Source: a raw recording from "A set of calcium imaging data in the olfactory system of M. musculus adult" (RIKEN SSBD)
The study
In vivo two-photon GCaMP imaging of sensory neuron cell bodies, their axon terminals in olfactory bulb glomeruli, and mitral/tufted (M/T) cell dendrites and cell bodies, comparing activity during nasal airflow and during odors.

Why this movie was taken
It is one of several repeat trials of field "anterior2" at airflow rates 50, 100 and 200; this is rate 50 (probably mL/min), trial 3. It shows M/T cell dendrites in glomeruli of a living mouse. GCaMP variant and genotype are not given. Both panels show the same 509 x 509 µm field (1.99 µm per pixel). Left: fluorescence in gray, fixed contrast, gamma 0.8, lightly smoothed. Right: dF/F against the mean of 0-9 s, 4 µm blur: black no change, red +30%, yellow +80%, white +150% or more, blue -25%, cyan -50%. There are 104 frames, 0.429 s apart, 3-frame running mean, 0.0-44.2 s of a 45 s recording. Airflow times are not recorded; onset at about 13 s is only inferred from other sampled trials, and the end is unknown. There is no motion or bleaching correction, and detector offset is not subtracted. Sniffs cannot be resolved; fast flicker or banding may be aliasing. The recording was not chosen for its content and may be uneventful.

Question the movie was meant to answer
Does M/T dendrite fluorescence in this field change during nasal airflow at this rate, and if so where, when and in which direction?

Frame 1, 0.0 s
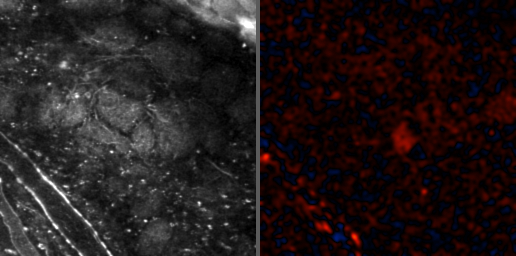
Mitral and tufted (M/T) cells carry the olfactory bulb's output, and here their apical dendrites fill glomeruli, seen as rounded patches of neuropil tens of micrometres across, packed together mid-field and fainter around them. Thin processes run between and around these patches, probably dendrites entering or skirting them. The paired bright lines in one corner are probably walls of surface blood vessels. In general, each glomerulus gathers axons from sensory neurons expressing one odorant receptor. These axons release glutamate onto M/T dendrites, while periglomerular and other interneurons inhibit the dendrites and limit release. Sensory neurons also differ in how strongly they respond to the mechanical push of air, and airflow has been reported to drive about half of glomeruli (PMC13116878). Airflow without added odor could therefore excite M/T dendrites or, through inhibition, quiet them. GCaMP reports the resulting dendritic calcium.

At this point, before the inferred airflow onset, most glomeruli sit within a few percent of their own 0-9 s average. Two patches are the exceptions: calcium is raised by about 12% across one small glomerulus on the lower edge of the central cluster, and by about 8% in a dim patch at the field edge level with the cluster. Such patch-wide rises are expected if dendrites in a glomerulus share input, and are probably spontaneous or breathing-driven. Paired rises and falls along the vessels more likely reflect slight tissue movement than neural calcium.

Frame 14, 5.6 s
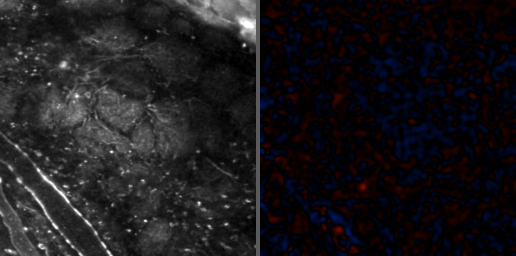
The small glomerulus on the cluster's lower edge loses its raised dendritic calcium within about a second, dips marginally below its mean by 1.7 s and then stays near it. The dim patch of neuropil at the field edge settles over the same time. Such brief, patch-wide decays fit the end of a spontaneous or breathing-driven burst shared by dendrites of one glomerulus, with calcium being cleared and GCaMP unbinding it. The weak elevation of about 2% across the rest of the field fades too, which could instead reflect bleaching or tissue settling, especially since the vessel walls change with it.

After that, individual glomeruli waver by only a few percent. The lower-cluster neuropil on the vessel side rises by about 4% near 2.1 s and settles, and the round central glomerulus dips by about 3% near 5 s. M/T dendrites therefore idle near rest here, with neither sustained excitation nor sustained suppression.

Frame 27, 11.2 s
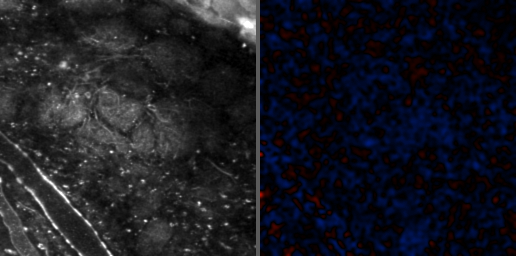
Single glomeruli fire brief, weak bursts before the inferred airflow. At 6.4 s dendritic calcium rises by about 4% averaged over the isolated glomerulus below the cluster and has about halved by 7.3 s. By then the glomerulus on the cluster's far side from the vessels has risen by about 5%, with weaker signal in the dim neuropil beside it, and it is back down by 8.6 s. Each rise largely fills one patch while most neighbours stay flat, as expected when M/T dendrites share receptor input and excite one another locally. The staggered timing argues against one field-wide drive or movement.

Much of the cluster then sits about 3-5% below its mean, most clearly the small lower-edge glomerulus, at about 6% below at 10.3 s. Its burst at the start lifted the 0-9 s average by only about 1%, so the dip mostly reflects a real fall in fluorescence: a lull in input, local inhibition, or, for the weak and wider part at 11.2 s, bleaching or focus drift. None of this can yet be credited to airflow.

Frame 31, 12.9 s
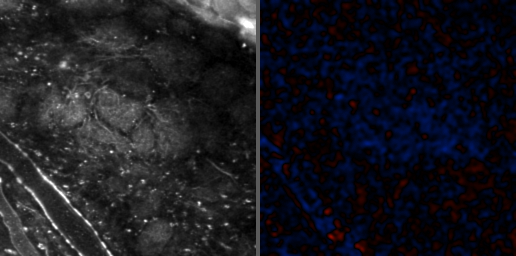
No glomerulus fires a clear burst in this interval, and M/T dendrites remain in a lull. In the cluster glomeruli farther from the vessels and the dim neuropil beside them, fluorescence stays about 3-5% below its mean through 12.9 s, so the wider dip seen at 11.2 s was not momentary flicker. The isolated glomerulus below the cluster stays about 4% low and returns to its mean only at 12.9 s, which fits rest after its earlier burst.

The sparse neuropil below the cluster wavers by only 1-2%, too little to separate from noise, and the tissue hardly shifts sideways. Weak diffuse dendritic activity remains possible there, but nothing fills a glomerulus as shared receptor input would make it do. With airflow inferred to start only at about 13 s, there is no convincing airflow response yet.

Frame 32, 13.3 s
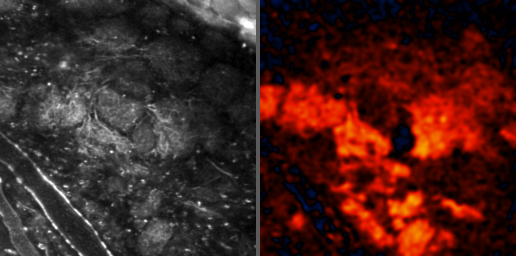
Many M/T dendrites are now strongly excited together, the first field-wide response and close to the inferred airflow onset. Within one frame, average calcium signal rises roughly 30-45% in glomeruli at both ends of the cluster, the one nearest the vessels, the isolated glomerulus below and a previously faint one beside it. Dendrites running between glomeruli and a thin process below the cluster light up too, so calcium rises along branches as well as within tufts. The rise stops at glomerular borders and the tissue barely shifts, which argues against movement. Repeat trials of this field start within about one frame of this time, so a chance sniff or arousal is unlikely; mechanosensitive receptor input is the probable drive, though a sniff or trace odor brought by the flow remains possible.

The fainter start in glomeruli above the cluster is mostly an effect of line-by-line scanning, since the fraction of the rise captured grows smoothly down the image. Real selectivity shows among tissue scanned together: neighbours have gained about a quarter of their eventual rise, but the round central glomerulus only about 8%, and its small lower-edge neighbour, just below its mean, nothing clear. Their receptor input is weaker or later, or interneurons hold them down.

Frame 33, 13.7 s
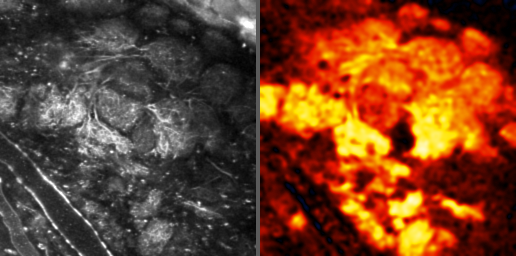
The excitation grows and now includes most M/T dendrites in the field. The strongest glomeruli, at the cluster's far end and lower edge and below it, climb to about 75-100%, showing that calcium entry still outpaces clearance, although the running mean stretches this rise. The upper far-side glomeruli and the dendrite bundle arching over the cluster reach about 45-60%. They show a smaller share of their rise in step with the order in which lines are scanned, so this difference need not mean later receptor input.

The round central glomerulus has gained only about 35%, and it lies level with glomeruli that have reached about 75%, so scanning cannot explain its weaker, later response: drive or inhibition differs there. Its small lower-edge neighbour rises only about 5% while glomeruli scanned with it reach 90-100%. Its dendrites may have little or slow airflow-sensitive input, or be held down at first by interneurons.

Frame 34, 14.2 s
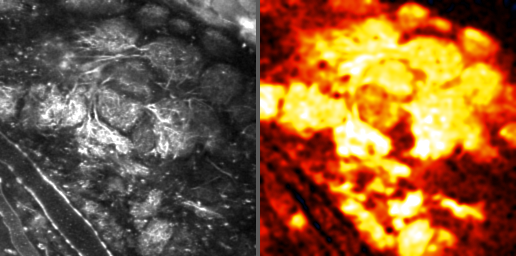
M/T dendrites are still being driven upward across the field. The upper far-side glomeruli and arching dendrite bundle roughly double their rise to about 85-105%, while the strongest glomeruli at the cluster's far end and lower edge reach about 120-140%. The three-frame mean turns an abrupt onset into a ramp of this length, and the upper tissue catches up in the order of scanning, so nearly all of these dendrites could have been excited at the same moment. The isolated glomerulus below and the lower cluster reach their peak here.

The round central glomerulus reaches only about 60%, supporting weaker net drive. Its small lower-edge neighbour now clearly rises, by about 20-25%, at least a frame behind glomeruli scanned with it, so its dendrites are excited late rather than suppressed, perhaps helped slightly by light scattered from bright neighbours. Small round spots among the active dendrites stay low, perhaps unlabelled cell bodies or capillaries, and the vessel interior brightens by less than a tenth, so the excitation remains mainly in dendritic neuropil.

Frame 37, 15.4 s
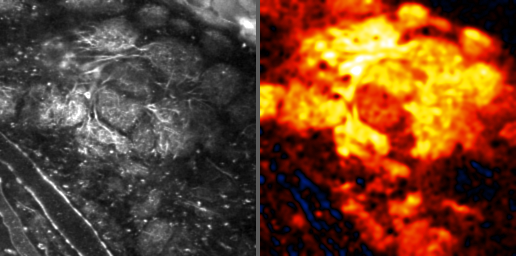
The field-wide excitation of M/T dendrites peaks and starts to subside, so clearance now outpaces calcium entry in most of them. The upper far-side glomeruli and arching dendrite bundle still climb at 14.6 s, many to about 115-130%, while glomeruli at the cluster's far end and lower edge have levelled off. The isolated glomeruli and thin process below the cluster then fall fastest, to roughly 20-45% by 15.4 s. Much of the cluster stays near 70-80% and the bundle near 100%, while the round central glomerulus, which peaked at about 70% at 14.6 s, slips to about 40%. Weakening receptor input, recruited inhibition or a brief drive could each explain this; unequal decay suggests that drive or inhibition differs between glomeruli.

The small lower-edge glomerulus peaks late, at about 35% at 15.0 s, and falls to about 25% by 15.4 s. Its neighbours peaked earlier and were already dimming, so scattered light alone cannot explain it: its dendrites are excited later and more weakly. The vessel walls and nearby sparse tissue dip slightly, by far too little to account for the decline.

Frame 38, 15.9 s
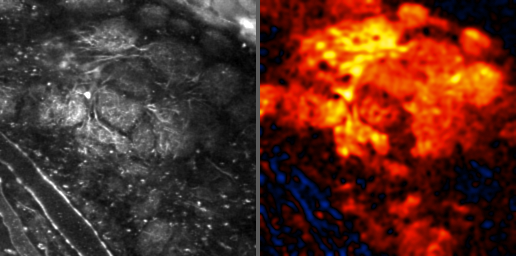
M/T dendrites lose calcium quickly across most of the field, the steepest decline so far. Glomeruli in the vessel-distant part of the cluster roughly halve, from about 70% to 35-40% above baseline within one frame, and the thin process below fades too. So fast a fall, even after frame averaging, suggests calcium entry has dropped sharply, through receptor adaptation, inhibition or a pause between breaths.

The decay is uneven. The arching dendrite bundle and the glomerulus beside it stay highest, at about 60-70%, perhaps because their drive lasts longer. The round central glomerulus holds near 30%, so its neighbours have nearly come down to its level, and its small lower-edge neighbour falls to about 14%, so its late excitation was brief. A cell body on the cluster's vessel side, with a tapering process, stays above 130%, clearing calcium more slowly than the dendrites around it or still firing.

The vessel in the corner starts to widen slightly, so the paired dips along it probably mark the start of dilation rather than focus drift. Airflow need not have ended.

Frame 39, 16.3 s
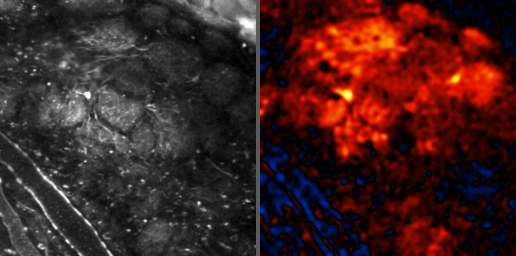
Calcium keeps draining from most M/T dendrites, with no sign of a second burst of excitation. Glomeruli in the vessel-distant half of the cluster roughly halve again, to about 15-20% above baseline, so the last drop was not a one-frame dip. The arching dendrite bundle and the glomerulus beside it fall to about 30-45%, and the isolated glomeruli below retain only weak signal.

The round central glomerulus falls more slowly, to about 25%, and now matches or exceeds neighbours that peaked far higher. Its dendrites probably receive weaker but longer-lasting drive, or less late inhibition. Its small lower-edge neighbour returns to about its mean.

Two compact structures hold their calcium. A spot beside the outermost far-side glomerulus stays near 95%, possibly a juxtaglomerular cell body or thick dendrite, and the cell body near the cluster's vessel side stays near 140%. The same body stays bright at this moment in repeat trials, so slow clearance or continued firing explains it better than movement. The dips along the vessels fit the vessel's continuing dilation.

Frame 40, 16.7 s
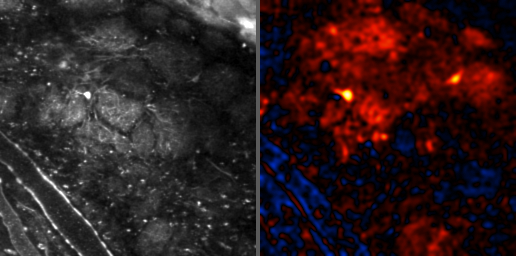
Dendritic calcium keeps draining from most M/T dendrites. The small lower-edge glomerulus now falls about 4% below its mean across its patch, which only returns it to the level it held just before the response. New suppression is therefore not yet shown, although the fall stops near its border, as expected if its dendrites share reduced input or local inhibition.

The arching bundle drops to about 12%, the glomerulus beside it to about 23%, and the glomerulus nearest the vessels to about 8%. The round central glomerulus remains near 18%, above most of its neighbours, which supports its weaker but more sustained drive.

The spot beside the outermost far-side glomerulus fades to about 80%, consistent with slow clearance. The cell body near the vessel side stays near 140% and its tapering process is bright too, as expected if the whole neuron still holds calcium. The vessel has widened by roughly 0.7 micrometres, its walls moving apart, so the dips along it probably report dilation. In other bulb imaging, even weak dendritic calcium signals trigger such increases in blood flow (PMC6405955).

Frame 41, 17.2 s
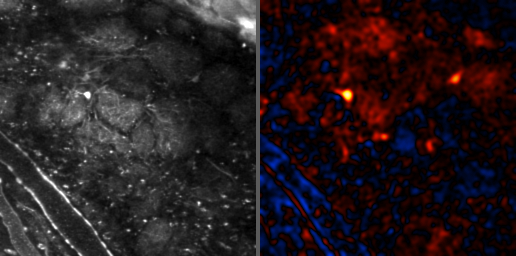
M/T dendrites are approaching their pre-airflow calcium level, and the decline is slowing as clearance removes what remains. The arching bundle is at about 6%, the glomerulus beside it near 13% and the round central glomerulus near 10%, so the latter's drive outlasted its neighbours' only briefly. The glomerulus nearest the vessels is now close to baseline.

The small lower-edge glomerulus sinks to about 8% below its mean, now slightly lower than before the response, while the far-side glomerulus beside it is still at baseline. Its early burst lifted the reference mean by only about 1%, so reduced receptor input or local inhibition is plausible, though the step is small.

The cell body near the vessel side stays at about 135% as nearby neuropil fades, and its tapering process is raised with it. It is probably a juxtaglomerular or tufted neuron that fires longer or clears calcium slowly. The vessel stays widened, so the dips along it fit dilation.

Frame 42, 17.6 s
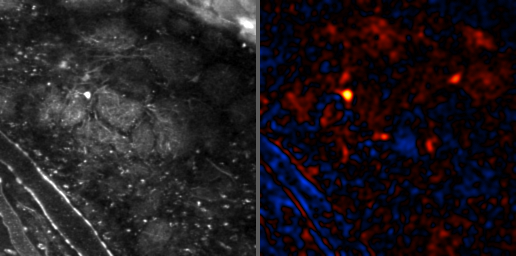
Most M/T dendrites have nearly finished clearing the calcium from this burst, and no new drive appears. The round central glomerulus drops by more than half, to about 4% above baseline, while the arching bundle and the glomerulus beside it keep about 4-8%. If airflow is still on, its drive has become too weak to hold dendritic calcium up, probably through receptor adaptation or inhibition.

The small lower-edge glomerulus stays about 8-9% below its mean and does not rebound. A dip this lasting, filling the patch while neighbours sit at baseline, fits reduced input or local inhibition better than focus or blood-volume change, which should not respect its border.

Compact bright structures now behave differently from one another. The spot beside the outermost far-side glomerulus fades to about 45%, consistent with slow calcium clearance. The cell body near the vessel side declines only to about 120%, as expected if it is still firing or clearing slowly, and two small spots at the cluster's lower edge persist. The vessel has widened by about 1 micrometre, roughly 2% of its width, as activity-driven dilation would do.

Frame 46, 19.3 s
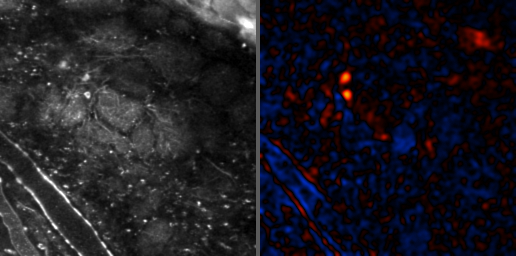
M/T dendrites finish clearing the burst's calcium and settle at or slightly below their pre-airflow level. The arching bundle and the round central glomerulus are near baseline by 19.3 s, and the isolated glomerulus below slips about 4% under its mean. In trials of this field at higher flow rates, most glomeruli are still excited at this time, so airflow probably continues here but is too weak to hold dendrites active. The small lower-edge glomerulus stays about 8-9% low across its patch, without deepening.

The cell body near the vessel side now fades steadily to about 65% and shows a ring with a dark centre, as expected for a neuron whose nucleus excludes GCaMP. A neighbouring body rises meanwhile from about 30% to 65%, so a second neuron is firing late. The same exchange occurs at the same time in repeat trials, which makes focus shift an unlikely cause. A dim patch near the bright tissue at the field edge also stays raised, by about 10% on average. The vessel remains widened.

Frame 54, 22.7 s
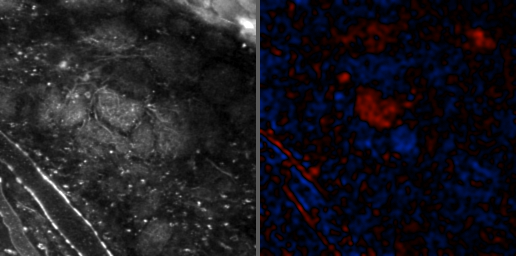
The round central glomerulus starts a weak burst of its own while most M/T dendrites stay at rest. Its calcium is near baseline at 21.5 s, then rises to about 9-10% by 22.7 s, filling the patch and stopping at its border. It was among the weakest responders to the field-wide burst, so its dendrites are excitable and probably receive separate drive, either delayed receptor input or release from inhibition. The glomerulus beside the arching bundle joins faintly, at about 4%, and the isolated glomerulus below recovers from its dip to about its mean. These unequal, staggered rises differ from the common burst. In repeat trials the same central glomerulus is again active some time between about 18 and 28 s, so the drive is probably a late consequence of the airflow rather than chance.

The small lower-edge glomerulus stays about 8% low even as its neighbour brightens, so scattered light adds little there.

The bright cell body returns to baseline by about 21.5-22 s, and its neighbour drops from about 65% to 20%, as calcium clears after late firing. The vessel begins to narrow again.

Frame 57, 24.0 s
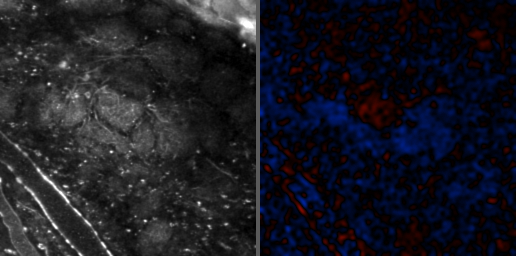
The round central glomerulus ends its separate burst while dendritic calcium in its neighbours sinks below the pre-airflow mean. It holds about 7% above baseline until 23.2 s, then falls to about 4% by 24.0 s, so clearance again exceeds entry. The glomerulus beside the arching bundle fades to baseline, and the isolated glomerulus below stays about at its mean.

The glomerulus nearest the vessels dips to about 4% below its mean at 23.6 s and 6% at 24.0 s, and the far-side and lower-cluster glomeruli reach about 5% below by 24.0 s, joining the small lower-edge glomerulus, still about 8% low. These patches surround a glomerulus that stays raised, which argues against bleaching or uniform dimming. Similar dips appear at this time in repeat trials, and at higher flow rates the maintained excitation collapses at about 24 s, so this probably marks the end of airflow and a brief loss of tonic receptor input or a spell of inhibition. The dips grow as the central burst fades, giving little direct support to inhibition driven by it.

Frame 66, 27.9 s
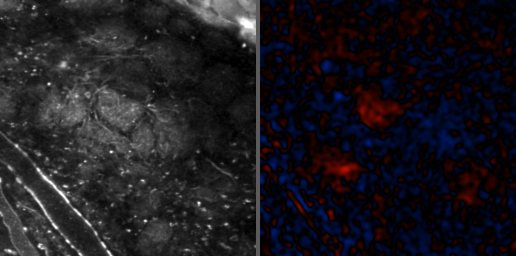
Two late activities overlap. The round central glomerulus fires again on its own: its dendritic calcium drains nearly to baseline by 25.3 s, climbs to about 8% by 26.2-26.6 s, sags to about 3% at 27.5 s and rises again by 27.9 s, each time largely within its border. It therefore gets drive of its own, probably bouts of receptor input amplified by local dendritic excitation; aliased breathing could shape the timing.

A separate rise starts in dim neuropil between the cluster and the vessels, at about 5% by 26.2 s and 15% at its core by 27.9 s, while a weaker patch appears beside the thin process below the cluster. These may be deeper or dimmer glomeruli. Repeat trials show the same neuropil starting within seconds of this time, after the probable end of airflow, so it looks like a delayed or rebound response rather than spontaneous firing.

The neighbours' dips deepen to about 5-8% at 24.5-25 s, then ease, earliest nearest the vessels. The small lower-edge glomerulus is still about 9% low at 25.3 s and recovers within about a second, so its suppression ends soon after airflow probably stops. Recovery argues against bleaching.

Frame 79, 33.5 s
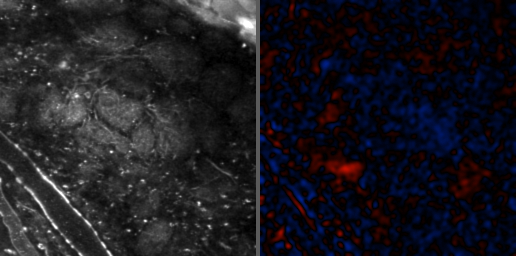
The round central glomerulus goes quiet while activity grows elsewhere, so M/T dendrites take turns rather than share one drive. Its calcium drains from about 7% to 3% by 29.6 s and reaches baseline by 30.9 s, without another clear burst.

The dim neuropil between the cluster and vessels instead stays raised throughout, dipping at 28.8 s and climbing to about 28% averaged over its core, near 40% at its brightest, by 32.2 s. Clearance alone would have erased an earlier burst within a few seconds, so calcium entry is being renewed, probably by repeated receptor input or local excitation. The same patch is active at the same time in every repeat trial examined, which rules out tissue drift as the main cause and ties it to the stimulus sequence.

The patch beside the thin process rises to about 9% by 29.6-30.0 s, nearly vanishes at 30.9 s and returns to about 8% by 32.6 s, supporting a separate, intermittently driven glomerulus, and the isolated glomerulus rises by about 4% near 31 s. The far-side dip lifts by 31.7 s, then returns by 33 s, fitting fluctuating input or inhibition better than bleaching.

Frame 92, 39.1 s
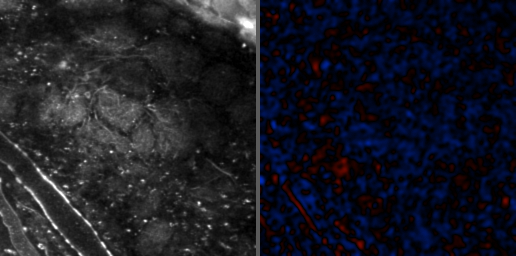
The late activity dwindles without another field-wide burst. The dim neuropil between cluster and vessels stays about 15-18% above its mean until 35.6 s, falls to about 7% by 37.3 s, recovers slightly to 10%, then shrinks to a small core of about 6% by 39.1 s. This is far slower than decay after the main burst, so calcium entry probably weakened in steps as its drive waned. The same slow decline follows in repeat trials. The patch beside the thin process fades by about 35 s.

Far-side glomeruli swing from about 6% below their mean at 34.7 s to 2-3% above it at 36.0 s, then dip again by 37.3 s. This brief recovery argues against bleaching as the main cause and fits fluctuating input or inhibition. The small lower-edge glomerulus rises only faintly near 34.3 s, too weakly to call a burst.

By 39.1 s most dendrites, including those of the quiet central glomerulus, sit about 1-5% below their mean. Such a shallow, diffuse dip could reflect fewer bursts, bleaching or drift, and no visible excitation is being sustained.

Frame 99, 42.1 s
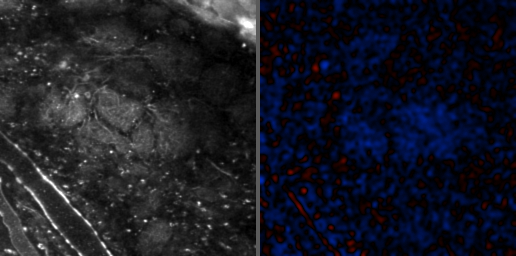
Far-side M/T dendrites sink again below their pre-airflow mean while isolated glomeruli produce only faint, brief activity, so no common drive returns. The far-side dip is about 4-5% and mottled until about 40.3 s, then gathers into a glomerulus-sized patch and reaches about 7% by 42.1 s, as the lower-cluster neuropil nearer the vessels and the small lower-edge glomerulus fall by a similar amount and the glomerulus beside the arching bundle dips faintly. Neuropil between the patches changes less, which argues against uniform bleaching. This region recovered from earlier dips, so its receptor input or local inhibition probably fluctuates. Repeat trials show weaker or no dip this late, so it is more likely ongoing variation than part of the airflow response.

A patch beside the thin process rises by about 2% at 39.9-40.3 s, barely above noise, and the isolated glomerulus climbs from about 4% below to 2% above its mean by 41.2 s before sinking again. The neuropil between cluster and vessels loses nearly all its remaining signal, consistent with its input ending. The central glomerulus stays quiet.

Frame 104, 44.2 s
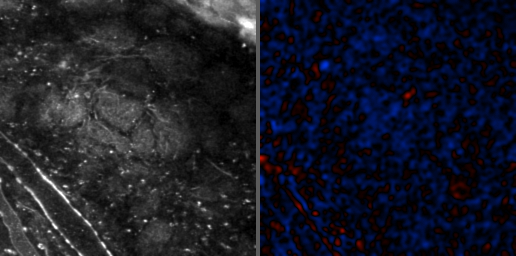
M/T dendrites end the recording without renewed common drive. The far-side and lower-cluster dips hold at about 7-8% through 43.3 s, then ease to about 4% by 44.2 s, while the round central glomerulus and the glomerulus beside the arching bundle slip to about 6% below their means. The field as a whole is about 3% low, so bleaching or slow focus drift could contribute alongside fluctuating input or inhibition; the tissue shows no sudden sideways shift.

Two late local rises appear only in the last two frames. A compact spot among the dendrites at the cluster's far-side edge reaches roughly 20%, and a ring-like patch beside the thin process about 10%. Both are too brief to separate a new burst from a slight change of focus.

Overall, most dendrites showed one strong, transient excitation near the inferred airflow onset, unequal between glomeruli. Later rises in the central glomerulus and in the neuropil toward the vessels recur in repeat trials, so they probably belong to the delayed response to airflow. The small lower-edge glomerulus stayed modestly depressed from about 17 to 26 s, while the shallow dips at the end remain unexplained.

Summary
M/T dendrites in each glomerulus share receptor-neuron input, and local interneurons limit their excitation. GCaMP reports the resulting dendritic calcium. Before about 13 s, single glomeruli produced only brief bursts of about 4-12%. At 13.3 s most glomeruli and connecting dendrites were excited together, many reaching 90-140% above baseline by 14.2-14.6 s; the apparent lag of some glomeruli follows scan order. Calcium then drained unevenly and was near or below baseline by about 19 s. Mechanosensitive receptor input probably drove the rise, while adaptation, inhibition or brief drive could have ended it. The round central glomerulus responded less (peak about 70%), and its small lower-edge neighbour less and later (about 35% at 15.0 s). From about 16 s the corner vessel widened by about 1 micrometre, as activity-driven dilation would do, and narrowed again after about 22 s. The central glomerulus was weakly active again at about 22-29 s, and dim neuropil toward the vessels from about 26 to 38 s. There was no second common burst.

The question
The movie answers yes for excitation. M/T dendrite fluorescence rises across most glomeruli from 13.3 s, peaks at 14.2-15.0 s and is largely lost by 17-19 s. Rises that follow glomerular borders and very small tissue shifts argue against movement. The same onset, within about a frame, and the same pattern recur in repeat trials, so a chance sniff or arousal is unlikely, although no airflow record excludes a sniff or trace odor brought by the flow. At higher flow rates a maintained component lasts until about 24 s, so airflow here probably outlasted the burst; at this rate it did not sustain most dendrites. Decreases are small but partly reproducible: the small lower-edge glomerulus stays about 8% below its mean from 17 to 25.5 s (about 3% below its level just before onset, and about 4-6% below its mean in repeats), and several glomeruli dip by 5-8% at 24-25 s. These values come from a map without offset subtraction, so true changes may be larger. Whether input or inhibition causes the dips is not shown.

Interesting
1. The small lower-edge glomerulus rises late and weakly, then stays depressed until about 26 s. Its receptor input may be weak, slow and then reduced, or interneurons may hold it down. In other work, M/T suppression nearly always came with reduced glutamate input (PMC8059884). The timing is fairly sure, the cause is not. Image glutamate and dendritic calcium together, and block GABA receptors locally.

2. Dim neuropil toward the vessels becomes active at about 26-38 s, after airflow probably ended, and does so in every repeat trial examined. It may be a rebound from inhibition, delayed receptor input or feedback from other brain areas. The recurrence is clear, the mechanism unknown. Vary airflow duration while recording respiration, and see whether the activity follows the offset.

3. A cell body near the cluster's vessel side is still brilliant at 16.7 s, when most neuropil has faded, and returns to baseline by about 22 s; a neighbour brightens near 19 s. Both repeat in other trials at this rate, so activity is nearly certain. They may be juxtaglomerular or tufted cells firing late or clearing calcium slowly. Volumetric imaging with cell-type markers and targeted recording would test this.

